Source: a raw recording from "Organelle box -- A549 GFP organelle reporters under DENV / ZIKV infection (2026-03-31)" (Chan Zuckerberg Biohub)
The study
Live A549 human lung adenocarcinoma cells, each well carrying one GFP-tagged organelle marker (six in all), were imaged in 3D every 6 h on a spinning-disk confocal, with Dengue virus, with Zika virus, or uninfected (two wells).

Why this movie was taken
It is one of 9 Dengue fields with this marker, all from well C5; the archive also has 9 Zika (D5) and 18 uninfected (A5, B5) fields. The collection lets one marker be compared across conditions; this field was not chosen for what it shows. Left: GFP-tagged CLTA, a marker for clathrin-coated vesicles, as a maximum projection that may miss part of the cells' depth. Right: label-free phase, reconstructed from brightfield, one plane. Four frames, at 0, 6, 12 and 18 h after the first; filming began a few hours after virus was added, dose not given. 0.352 µm per pixel in the caption; fluorescence reduced in size, gamma 0.7, fixed contrast, the brightest parts can saturate. Bleaching, drift and focus are uncorrected. No channel shows which cells are infected. Cells can move, divide or detach unseen between frames, and fields of a well may overlap.

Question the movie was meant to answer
Do the distribution and brightness of the CLTA signal, and the cells' number and appearance in phase, change over 18 h in the Dengue condition, and does any change differ from uninfected or Zika fields?

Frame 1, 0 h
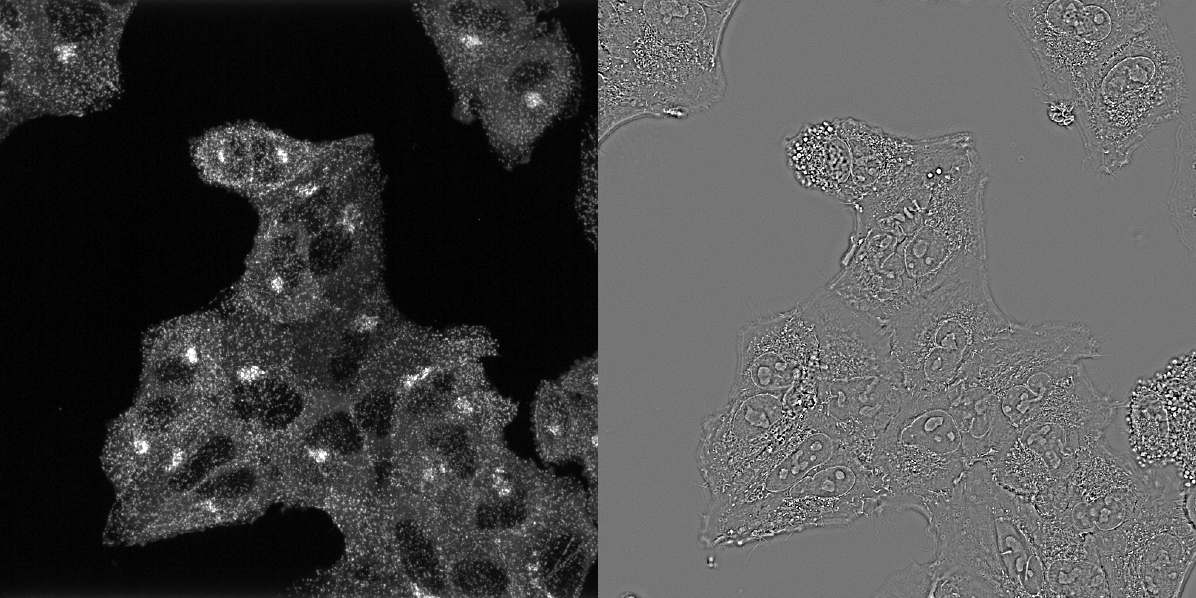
A549 cells, an epithelial-like lung tumour line, are growing here as a spread island with open substrate around it and parts of other groups at the edges. Clathrin light chain A is a subunit of the triskelions that assemble into coats. At the plasma membrane these coats bud cargo-laden vesicles inward; at the trans-Golgi network and endosomes they sort cargo such as lysosomal enzymes. Coats assemble and come apart within about a minute, so frames 6 h apart show the steady-state distribution, not individual vesicles.

Both pools look intact. Fine CLTA puncta cover the cells out to their margins, as expected for coated pits and vesicles, and most cells have a bright cluster beside the nucleus, probably trans-Golgi and recycling endosomes. The haze between puncta is probably unassembled clathrin. Puncta over the dark nuclei probably lie on membrane above or below, merged by the projection.

In other cells dengue commonly enters by clathrin-mediated endocytosis, then replicates on ER membranes and leaves through the Golgi, so infection could alter either pool. Entry has probably begun, but nothing here identifies infected cells. Most cells are flat with clear nuclei and nucleoli; a few are packed with refractile granules, possibly lipid droplets or vacuoles, which this early need not be viral.

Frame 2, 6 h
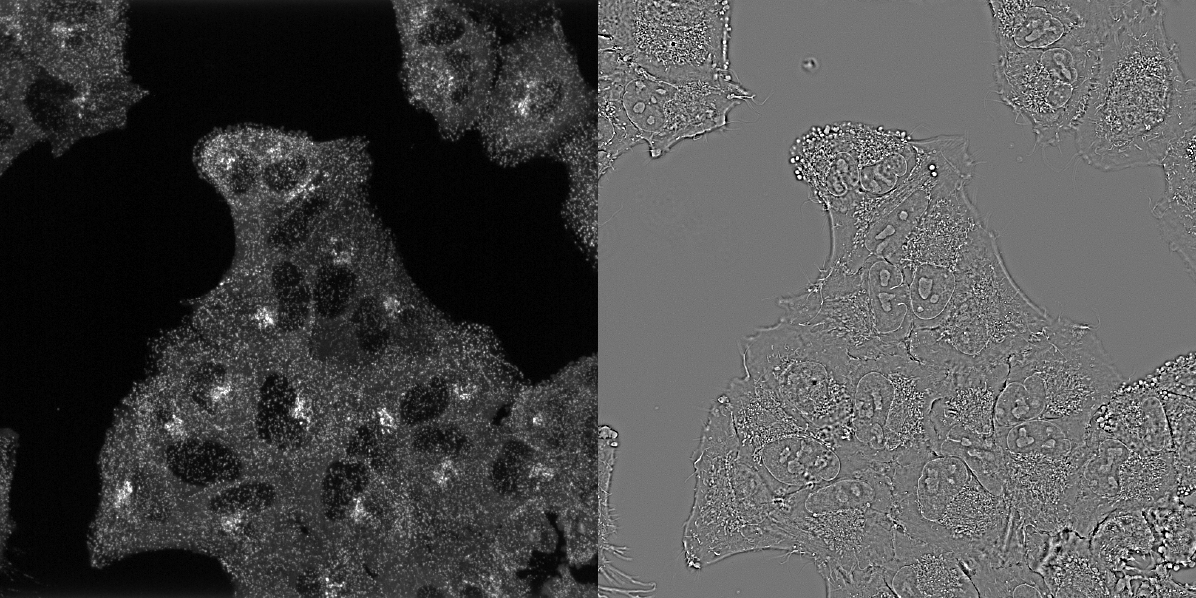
The island is still migrating and spreading, and clathrin traffic looks intact. Marginal cells have extended into the notch along the island's lower edge, closing most of it, and on the far side the island has met the neighbouring granular group. CLTA puncta still reach the advancing margins, so coats are probably still forming at the plasma membrane there.

The juxtanuclear pool persists in most cells, but several clusters look looser, as short strands and spots rather than compact patches. The trans-Golgi and endosomal membranes may have opened out as the cells flattened; an early viral effect is possible, and a focus shift could also contribute. A mild loss of peak brightness could be bleaching.

Near the contact with the granular group, a ragged CLTA-free gap has opened beside refractile cells, perhaps from local retraction or cell rearrangement. Elsewhere, nuclei and nucleoli remain clear and there is no widespread rounding. The granular cells persist without obvious spread of that appearance, so nothing here is specific to dengue.

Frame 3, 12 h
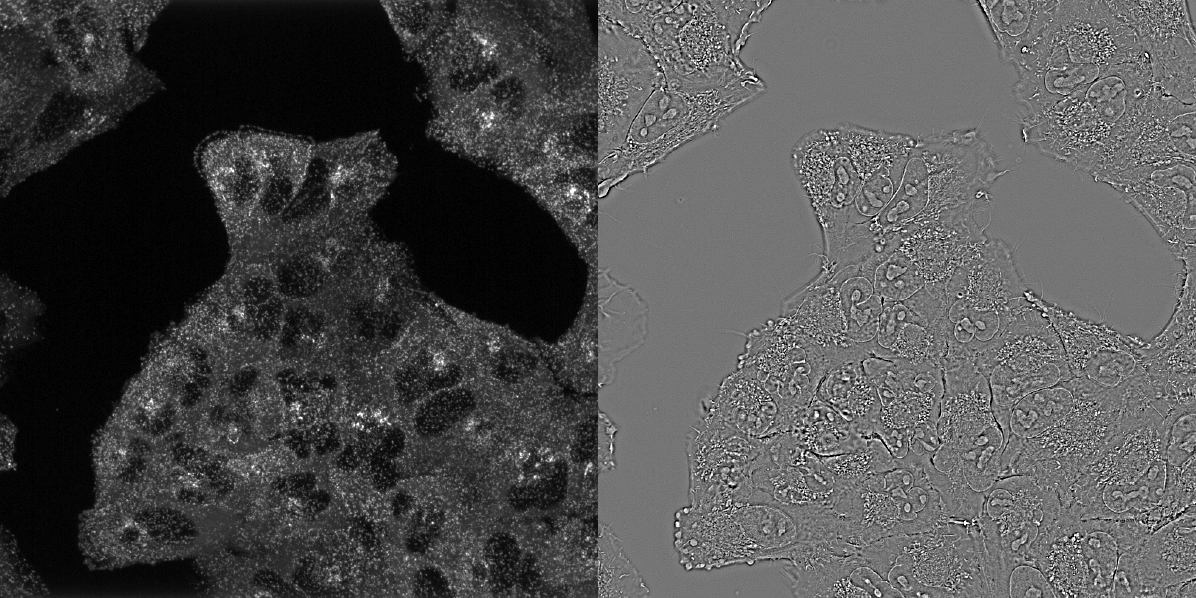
The cells are crowding together and joining neighbouring groups, as in a growing culture. A neighbouring group has advanced and now meets the island along its far side, leaving a bay of bare substrate rimmed by a smooth, concave margin, perhaps held under tension by actin. The ragged gap seen at 6 h has filled in, so it was a passing rearrangement rather than lasting retraction. Nuclei are more numerous and closer together within the island, probably through unseen divisions plus inward movement; several are lobed or curved around the organelle mass beside them.

CLTA puncta still cover the cells and reach their margins, so coats probably continue to form at the surface. The juxtanuclear pool is dimmer and more scattered in many cells of the island, yet bright clusters persist in others, including the neighbouring group. The area at least three times brighter than the typical cell level is about a quarter of its 0 h share, whereas three uninfected fields keep 57–72% by 12 h. Uniform bleaching would not change that ratio, and even the most crowded uninfected field loses less, so the trans-Golgi and endosomal pool is probably dispersing beyond the ordinary drift. Dengue is a possible cause, but all dengue fields share one well and infected cells are unmarked. Granular cells remain, also present in uninfected wells, with no widespread rounding or loss.

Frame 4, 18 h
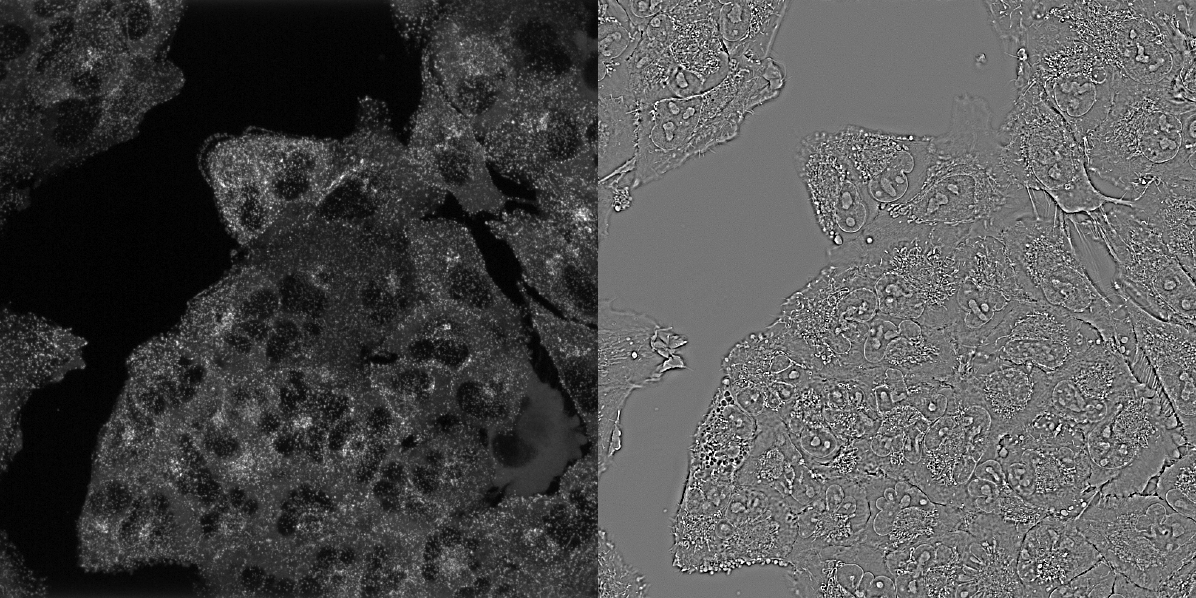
The island and its neighbour have nearly closed the bay by spreading toward each other, filling about 80% of it, so these cells still migrate at 18 h. The remaining cleft, at most about 10 µm wide, also runs into a contact that was joined at 12 h, so cells have pulled apart locally. Parallel strands crossing it in phase are probably retraction fibres. Crowding increases, without widespread rounding or detachment.

CLTA puncta persist in most cells, so clathrin still assembles. Juxtanuclear clusters are dimmer and more dispersed: very bright area is down to about a sixth of its 0 h share, whereas uninfected fields keep about half. This supports altered Golgi or endosomal membranes in this well, without proving dengue the cause. One cell beside the cleft is different: its CLTA is smooth haze with no detectable puncta in its cytoplasm, although adjacent cells are punctate. The haze is about as bright as its neighbours' average, so the clathrin is probably present but unassembled, from stress, injury or infection; its surface may also lie partly outside the imaged depth. It is flat, with nucleoli and a nucleus that excludes CLTA, so it is neither mitotic nor obviously lysed. Smooth patches around a nucleus at the field's edge suggest a second such cell.

A cell at the island's outer margin now holds coarse vacuole-like granules, but uninfected cells at 18 h can look similar. This field shows no clear culture-wide viral damage.

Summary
CLTA, a clathrin subunit, assembles into coats that bud vesicles from the plasma membrane and sort cargo at the trans-Golgi and endosomes. Within about a minute these coats come apart, so each frame shows the balance between assembled and free clathrin. At 0 h the A549 island carries puncta out to its margins, and most cells have a bright juxtanuclear cluster, probably trans-Golgi and recycling endosomes. By 6 h marginal cells have filled most of the lower notch and met a neighbouring group, and several clusters look looser. By 12 h nuclei are more numerous and closely packed, probably from unseen divisions plus inward movement, while a smooth-edged bay remains bare. By 18 h that bay is a narrow cleft crossed by thin strands, partly reopened along a contact that had been joined. Surface puncta persist in most cells, but the juxtanuclear pool is dimmer and more dispersed. The cells kept spreading, from about half to nearly three quarters of the field, and clathrin kept assembling, with no widespread rounding or loss.

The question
Partly. CLTA distribution and brightness do change: compact, bright juxtanuclear clusters loosen at 6 h and are mostly dim and scattered at 12 and 18 h, while puncta remain widespread. Phase shows more, closer-packed cells, although movement across the field's edges prevents attributing this to division alone; no culture-wide cytopathic change appears. Uninfected cells change the same way but less. The share of cell area at least three times brighter than the typical cell level falls to about 16% of its 0 h value by 18 h here, 18% in a second dengue field and 16% in a Zika field, against 48–54% in three uninfected fields from two wells. Overall signal falls 19–22% in the dengue fields, 18% in Zika and 11–15% in uninfected. Uniform bleaching cannot explain the ratio, and an uninfected field more crowded than this one keeps its clusters better. So loss of the juxtanuclear pool beyond the ordinary drift goes with virus, and dengue and Zika look alike. Dispersal of a cis-Golgi marker is known in other cell lines 48 h after infection with either virus (PMC8648732). Still, each virus has a single well, so a well or focus effect remains possible, and infected cells are not identified.

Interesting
1. One cell beside the cleft at 18 h has smooth CLTA haze as bright as its neighbours' average but no detectable cytoplasmic puncta; patches at the field's edge suggest a second. No comparably large smooth patch was found in five other fields, two viral and three uninfected. Coats may have disassembled through stress, injury or infection. The loss of puncta is clear, though incomplete depth coverage remains possible; the cause is unknown. Checking the full z-stack, then filming every few minutes with AP2, a viability dye and later viral-antigen staining, would test this.

2. The granule-packed cells at the island's tip and far side at 0 h look less coarsely granular by 12–18 h, while a marginal cell becomes coarsely vacuolated by 18 h. Both appearances also occur in uninfected wells, so they are probably not viral. The state may be reversible, but cell identity and focal plane are uncertain. Frequent tracking with lipid-droplet and lysosome dyes could tell.

3. Many nuclei at 12–18 h are lobed or curved around the organelle mass beside them; some are already indented at 0 h. Strongly lobed nuclei are also present in a crowded uninfected field at 18 h, so crowding may be enough to cause them and they are not a dengue sign by themselves. Whether they are commoner with virus is unmeasured. DNA and membrane labels in 3D, scored at matched density, would tell.

